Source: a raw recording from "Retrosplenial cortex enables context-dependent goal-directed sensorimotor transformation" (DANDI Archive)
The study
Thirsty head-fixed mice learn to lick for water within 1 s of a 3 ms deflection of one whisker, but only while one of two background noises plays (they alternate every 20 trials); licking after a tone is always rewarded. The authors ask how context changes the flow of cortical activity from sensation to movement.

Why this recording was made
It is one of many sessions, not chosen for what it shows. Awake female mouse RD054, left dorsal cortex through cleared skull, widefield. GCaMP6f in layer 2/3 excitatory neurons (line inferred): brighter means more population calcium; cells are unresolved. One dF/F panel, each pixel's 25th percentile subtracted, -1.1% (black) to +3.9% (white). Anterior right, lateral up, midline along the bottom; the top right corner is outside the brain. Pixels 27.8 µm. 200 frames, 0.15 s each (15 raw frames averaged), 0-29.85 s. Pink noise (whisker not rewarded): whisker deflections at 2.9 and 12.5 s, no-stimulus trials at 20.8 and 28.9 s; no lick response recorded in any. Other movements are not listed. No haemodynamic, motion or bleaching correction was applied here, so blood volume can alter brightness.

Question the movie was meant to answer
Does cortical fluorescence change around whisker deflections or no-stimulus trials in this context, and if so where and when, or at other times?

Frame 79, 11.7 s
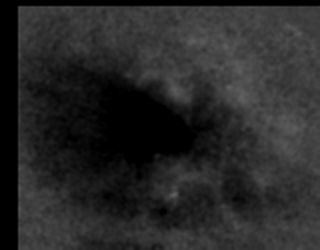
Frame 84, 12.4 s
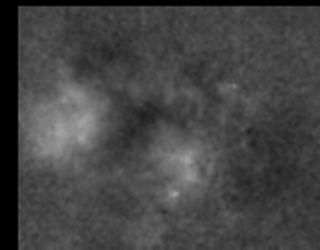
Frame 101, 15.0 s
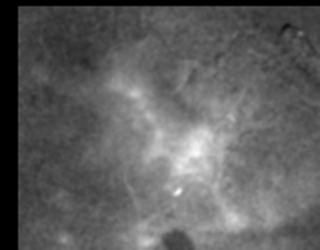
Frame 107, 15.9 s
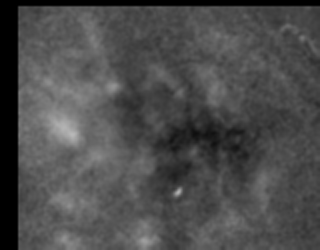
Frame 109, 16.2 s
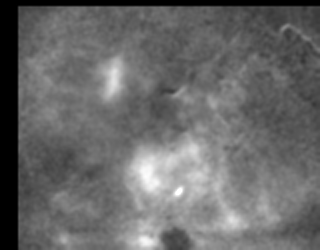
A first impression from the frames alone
Posterior surges follow central lulls at a short, fairly repeatable lag. Frames: central signal reaches or passes the display floor at about 11.7, 19.5, 25.2 and 26.3 s. A round posterior patch is then strong at about 12.3, 20.0, 25.8 and 26.6 s, so about 0.3-0.6 s later each time. In the reverse state, posterior cortex is low while central cortex is active (21.3, 27.8, 28.1 s). The notes describe a seesaw but not this order. The 20.4 s lull is an exception: retrosplenial cortex rises after it, not the visual patch. Inference: ending a central silence may hand activity to a posterior network, or a brief change in arousal may drive both in order. Blood volume could deepen the lull but would not easily produce a compact posterior rise.

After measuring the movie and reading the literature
Visual-area brightening often follows brief central silences
In one half-minute recording from one awake mouse, a patch at the back of the cortex (probably visual) lit up within a second of four of five brief central silences, but a fixed order is not established, the sequence was not found in five other recordings, and ordinary alternation between cortical regions explains it well.

Three tests the claim needs cannot be run here: averages over whole sessions, haemodynamic correction, and pupil or face regression. The test that could be run, repetition in other movies, came out against it: 0 of 5.

What is seen is modest but real. The mouse sits through unrewarded trials with no recorded lick. Central, roughly body and limb somatosensory, cortex goes dark for a few tenths of a second five times. After four of the five, a round patch further back, probably visual cortex by atlas position, becomes strong 0.45 to 0.9 s later. No circular shift in 177 matches that count, and phase-randomised traces give P=0.0012, or 0.008 after allowing for the choice of window. These figures are optimistic, because the tested events prompted the idea.

Order is not established. Two of the five lulls follow a posterior surge. After-minus-before comparisons are borderline (p=0.073 for level; 0.044 for counts). Posterior peaks have low central signal on both sides, and the correlation is no stronger when posterior trails. Including shallower lulls removes the effect; global regression weakens it. Alternation fits best.

Posterior cortex also dips at lull onset, in all five cases though once by only 0.27%. I first read this as a shared pause ending sooner at the back. The recovery order, 4 of 5, is matched by 41% of shifted traces, so I no longer favour it.

In the same mouse in the other context, three other GCaMP mice and one GFP mouse, the two regions mainly rise and fall together (r 0.59-0.79). Those clips contain licking, so they are imperfect replicates. Compact posterior surges appear in three of the GCaMP clips, often without a lull.

Could processing produce it? Averaging 15 frames (0.15 s) sets the lag resolution but cannot create a 0.45-0.9 s delay. Subtracting each pixel's 25th percentile only shifts baselines; clipping hides lull depth. Uncorrected blood could deepen lulls, since GFP falls centrally at 1.8% per 0.3 s against 2.8% here, but its largest fast posterior residual is 0.44% against 1.64%. The excerpt is the real weakness: 30 s can make a chance run of alternation look like a rule.

The source paper does not report it in the passages read. The nearest known result is anterior-posterior opposition with somatomotor-to-visual propagation under anaesthesia (PMC5648115); opposite arousal effects on barrel and visual cortex are known awake (PMC5883328). What remains new is four co-occurrences in one clip of one mouse. Cause and mechanism are untested.

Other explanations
1. A shared brief pause (slow-wave-like) that ends sooner and overshoots in posterior cortex: about 15%. For: posterior falls at 5 of 5 onsets (one by only 0.27%), mean beyond all 177 shifts; rebound 0/177. Against: posterior-first recovery in 4 of 5 is matched by 41% of shifts; over 7 fast drops the fall has p=0.15; GFP also recovers posterior-first in 2 of 3 fast drops by small margins; no EEG.
2. Arousal or small uninstructed movement driving areas in sequence: about 15%. For: arousal hyperpolarises barrel cortex while V1 first depolarises (PMC5883328); midline brightens at 19.65 and 26.4 s. Against: posterior falls first here. Needs pupil and face data, unavailable.
3. Central silence hands activity to a posterior network (the reader's idea): about 5%. Against: 20.4 s lull without patch; posterior already raised (about 1.1%) as the 25.2 s lull starts and surging before the 26.25 s one; absent elsewhere. Needs perturbation.
4. Blood volume, motion or processing: about 5% for the patch. GFP can fall centrally almost as fast (-1.8 vs -2.8%/0.3 s), so blood or movement may deepen the lulls, but its largest fast posterior residual is 0.44% against 1.64% here.
5. Response to the 12.5 s whisker deflection: excluded for the first surge, up by 12.0-12.3 s.

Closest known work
Nearest: PMC5648115 (opened at passages). Mouse widefield GCaMP6; under anaesthesia 0.4-4 Hz activity propagates from frontal somatomotor to visuoparietal cortex with anterior-posterior anticorrelation, which it says is not observed awake. Same: opposition along that axis, sub-second scale. Differs: anaesthetised; no lull-triggered lag. Left as new: only 4 of 5 co-occurrences in one awake clip.
PMC5883328 (opened at passages): in awake mice arousal hyperpolarises S1b, while V1 depolarises then hyperpolarises. Differs: voltage, locomotion/pupil, seconds.
PMC7758730 (opened at passages): 3-6 Hz power linked to disengagement, strongest in somatomotor cortex. Differs: power, no sequence.
PMC5328594 (opened at passages): varied spontaneous cortex-wide motifs in awake mice. No such sequence in the passages read.
PMC9876570 (opened at passages): hyperpolarisation around awake ripples, strongest in retrosplenial cortex. Differs: area and trigger.

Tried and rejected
13-event lull detection: no effect. Global regression: weakened. Fast-drop detector: rebound significant only in this movie. High-passed cross-correlation: extreme -0.32 at -0.15 s, no posterior-after peak. Posterior-first recovery, which I favoured in my first draft: failed its shuffle test. Motion and corner flicker: not at the lulls. Other ROIs: motor none (p=0.51), auditory and retrosplenial weak. Not testable here: pupil, face, EEG, haemodynamic correction, whole sessions, causal perturbation.

